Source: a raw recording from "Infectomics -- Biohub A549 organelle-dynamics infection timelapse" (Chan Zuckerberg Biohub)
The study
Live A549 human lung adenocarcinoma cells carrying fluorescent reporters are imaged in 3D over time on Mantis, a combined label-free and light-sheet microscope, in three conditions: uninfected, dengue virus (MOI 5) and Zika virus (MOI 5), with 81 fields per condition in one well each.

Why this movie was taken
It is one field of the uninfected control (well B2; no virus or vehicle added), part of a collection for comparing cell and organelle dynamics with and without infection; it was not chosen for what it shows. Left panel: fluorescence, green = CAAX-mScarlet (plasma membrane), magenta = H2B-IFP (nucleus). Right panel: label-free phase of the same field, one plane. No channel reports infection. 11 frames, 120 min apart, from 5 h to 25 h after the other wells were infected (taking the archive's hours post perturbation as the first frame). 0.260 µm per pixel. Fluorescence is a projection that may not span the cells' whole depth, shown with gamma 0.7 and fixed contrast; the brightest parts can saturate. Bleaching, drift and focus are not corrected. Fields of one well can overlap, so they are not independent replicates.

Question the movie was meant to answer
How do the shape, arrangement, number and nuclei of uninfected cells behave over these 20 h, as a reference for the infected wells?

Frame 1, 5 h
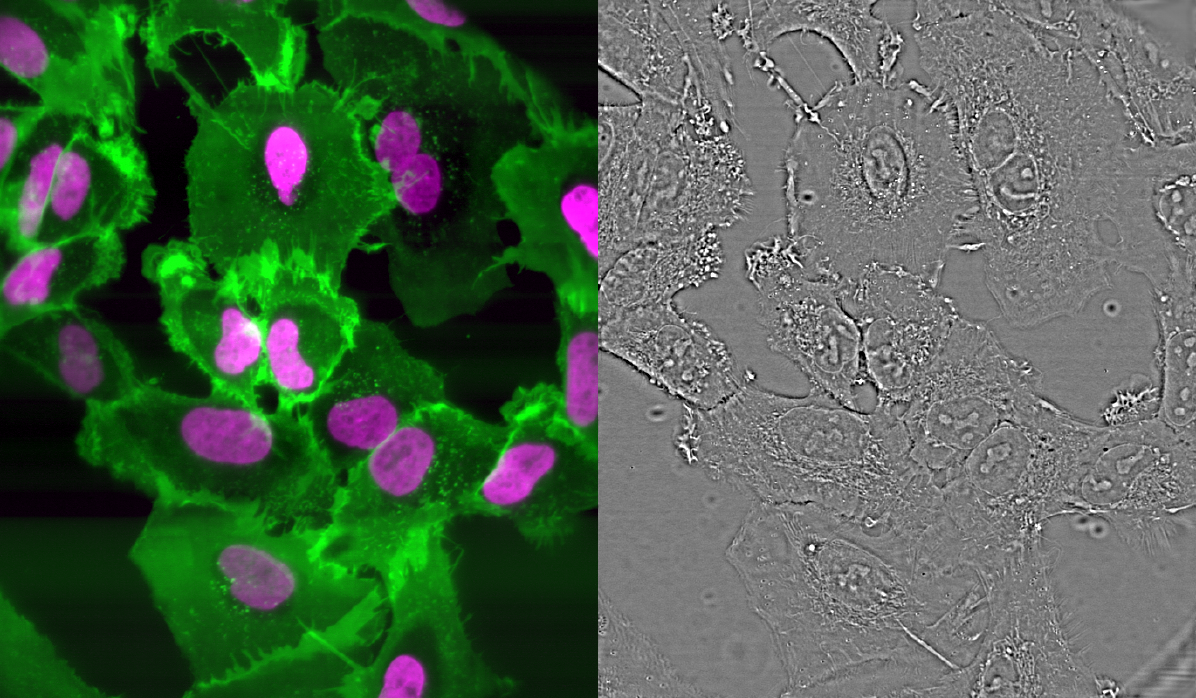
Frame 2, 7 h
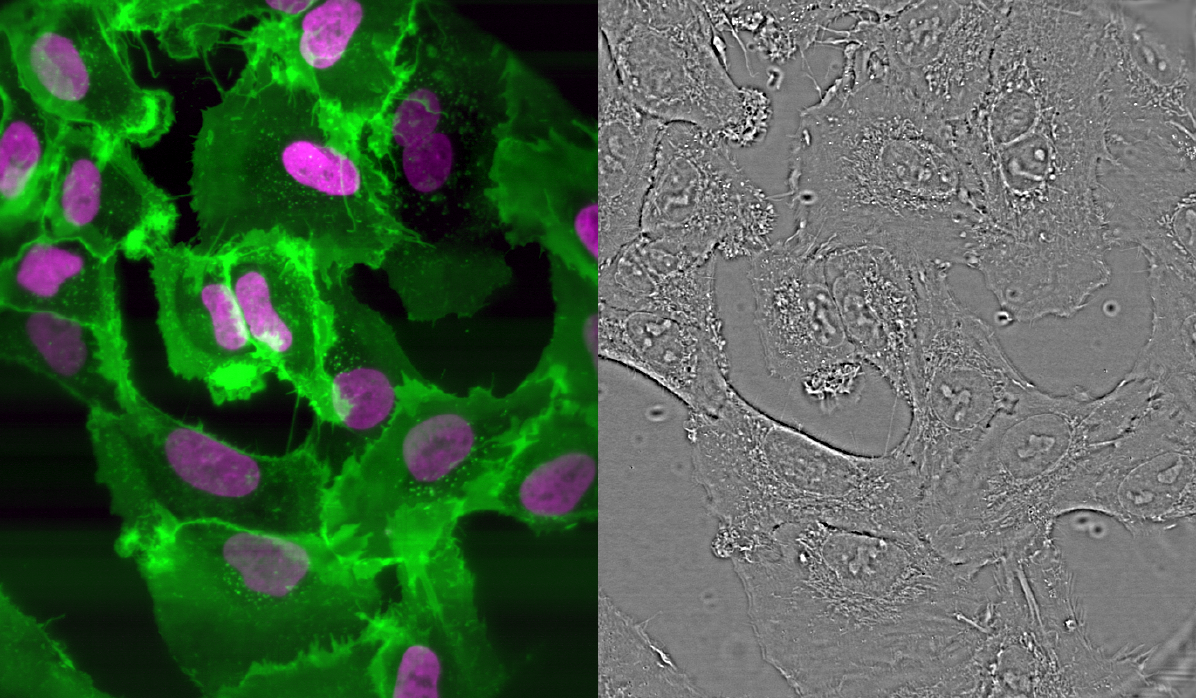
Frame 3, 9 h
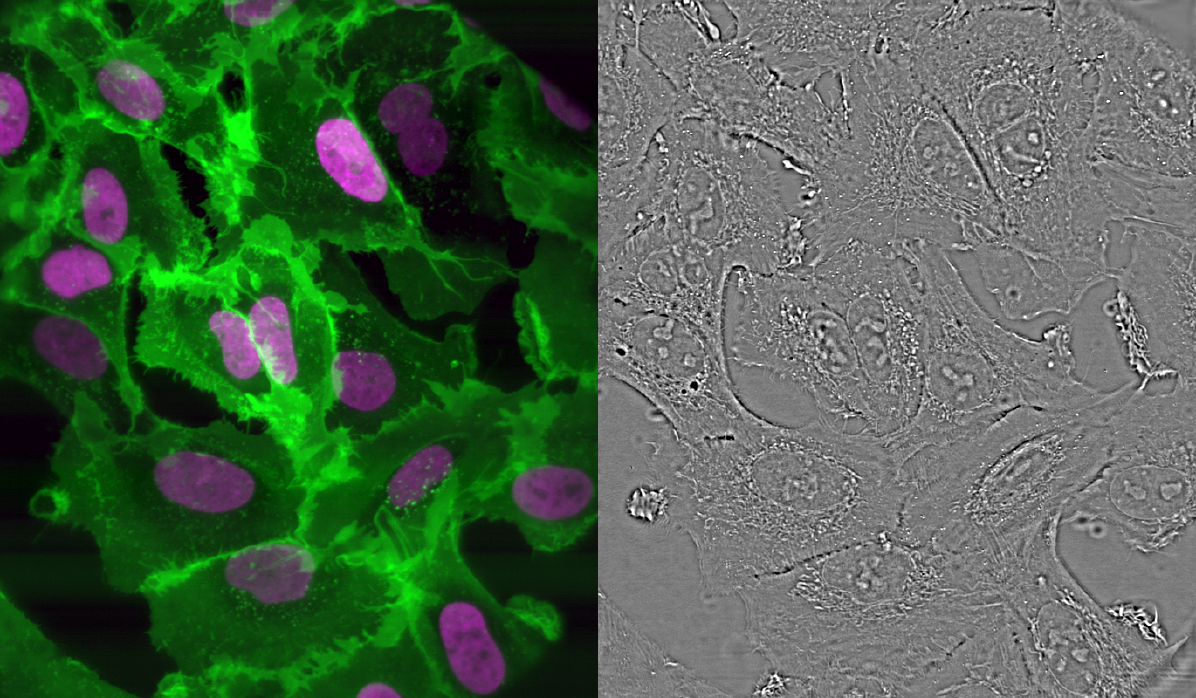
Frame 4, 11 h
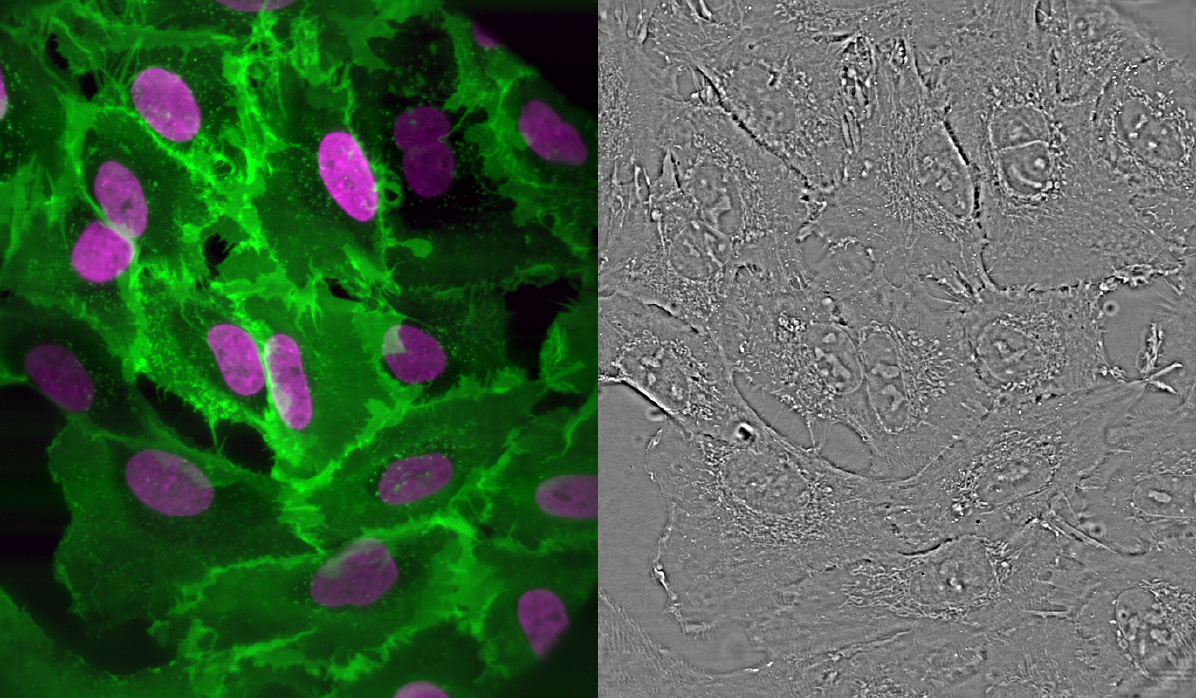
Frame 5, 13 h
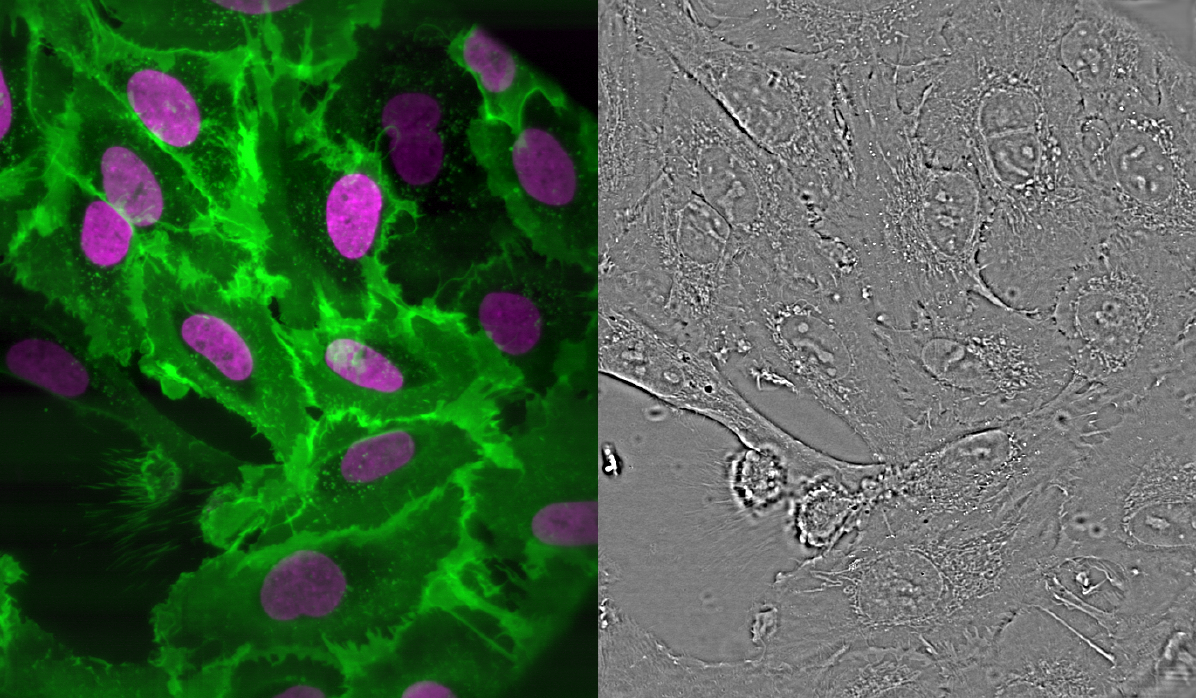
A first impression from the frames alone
H2B fades in the non-dividing binucleate cell more than in its neighbours. Seen: at 5 h its paired nuclei look comparable to several mononucleate cells. They dim through the movie under fixed contrast and are among the faintest nuclei at 25 h, while nuclei elsewhere stay clearly visible. Nearby nuclei closer to the field edge remain brighter, so an edge fall-off in illumination is not an easy explanation. Inference: reporter synthesis may not be replacing bleached or lost H2B in this cell, as could happen with a silenced transgene or low biosynthesis in an arrested cell. Nuclear thinning or movement out of the projected depth are alternatives.

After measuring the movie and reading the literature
One two-nucleus cell's label fades; position may contribute
In one large uninfected cell with two nuclei the nuclear label falls about five-fold in 20 hours, the steepest loss among 32 nuclei measured, but much of that is a general early drop and nuclei at the same place in other films also fade faster, so no link to having two nuclei is shown.

The tests that would decide the cause, namely full-depth signal, a light-dose map, a low-exposure control, reporter synthesis and an arrest marker, cannot be run on these movies. The position test that could be run went partly against a cell-specific cause.

The observation is real in one cell. A broad, flat cell at the upper right has two touching nuclei and does not divide in 20 h. With the display gamma undone, both nuclei start near 0.36, mid-range for the field, and end near 0.07, the faintest. Their outline area is constant, so integrated projected signal falls to 19%. Among 32 nuclei with stable masks in six movies, its two nuclei have the steepest integrated slopes. They are not a class apart: the next nuclei lie within or near their errors, and about 10 of the other 30 also decline.

Half of the fading is shared. Between 5 and 7 h, 22 of 22 unsaturated nuclei in five uninfected fields drop by 23-53%, while the CAAX field median does not; bleaching is the likely but untested reason. Afterwards the target keeps losing signal with a half-life near 16 h, whereas 3 of 3 other stable nuclei in its field hold level or gain. One hand-linked neighbour, cell 14, ends at 0.79 of its start because of an early abrupt drop.

The main counter-evidence is place. Three other stable nuclei fall in the same part of the image, all in other movies, and all are among the seven steepest. In that box non-target nuclei fade faster in 5 of 5 uninfected movies, though not by median in the Zika movie. The box was drawn after seeing the data, so its p values are optimistic. The target still fades about twice as much as these neighbours in place by integrated signal (-0.083 against -0.038 per step). An earlier whole-field regression could not see such a local effect.

Two nuclei as the cause is untested. All 3 measured paired-nucleus cells or pairs decline, but one pair may be sisters, two of the three sit in the same box, the third declines slowly, and single nuclei decline too. Low reporter expression, little biliverdin or low biosynthesis would look alike.

The projection could produce part of this. It may not span the depth, so thinning or movement in z is not excluded; clipped background adds up to about 0.01. CAAX is no steady control, since it dips to half near mid-movie.

No paper accompanies the data. The nearest opened paper, PMC4992171, covers infrared-protein photostability and biliverdin need. What remains is one cell with steep loss of unknown cause, and a warning that H2B-IFP brightness needs dose and position controls before infected and control cells are compared.

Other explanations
1. Position-dependent light dose, detection or background: 3 of 3 other stable nuclei in the same box are among the 7 steepest. Against: target steeper still, no Zika effect by median, regression null. About 30% as the main cause; likely contributes.
2. Low reporter expression or silenced transgene in this cell, not tied to two nuclei: fits single nuclei that also decline. No expression test. About 20%.
3. Low biliverdin: infrared proteins of this class need it. Not separable here. About 10%.
4. Binuclear or arrested state with low biosynthesis: 3 of 3 measured paired-nucleus cells or pairs decline and the target does not divide. Against: -0.014 in the one paired cell outside the box, declining single nuclei, possible sisters, no arrest marker. About 15%.
5. Change of nuclear thickness or exit from the projected depth: area constant and one phase plane sharp, but z is unseen. About 10%.
6. Uniform bleaching with neighbours growing: integrated signal of 3 of 3 neighbours is level or rising, which growth could produce. About 10%, overlapping with 2.
7. Background clipping: at most about 0.01 of 0.07-0.18. Under 5%.

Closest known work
Nearest opened: PMC4992171 (passages). Infrared proteins need biliverdin and differ in photostability in mammalian cells, miRFPs being several-fold more photostable than mIFP. Same: fading of this reporter class. Differs: no binucleate cells, no 20 h balance of loss and synthesis; the IFP variant here is not stated. Left as new: one cell's steeper loss, with cause untested.
PMC6386581 (opened, passages): over-large cells fail to scale biosynthesis with volume. Differs: yeast and fibroblasts with low DNA:cytoplasm ratio; a binucleate cell may have extra DNA.
PMC11026395 (search abstract only): a photobleached phytochrome-derived tag is restored by fresh biliverdin; a special non-covalent tag.
PMC4505553 (search abstract only): cytokinetic failure, binucleate tetraploidy and p21 in mouse cells; no reporter fading.
No search returned H2B-label loss in a binucleate cell during time-lapse.

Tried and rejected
My first report called position effects not significant and neighbours level. Re-testing changed this: the linear/radial regression of a check missed a local region of faster fading, so that claim is withdrawn. The claim that other paired-nucleus cells argue against binuclearity is also narrowed, since all measured ones decline. Fixed-threshold areas were rejected because they shrink as the cell dims (2644 to 2015 px); half-maximum masks did not. 5 h ratios alone were not used because many nuclei saturate and all drop by 7 h. Merged or split masks were excluded from integrated slopes; cells 8 and 9 by hand still merged. The within-cell position test had only 2 cells with opposite signs and decides nothing.

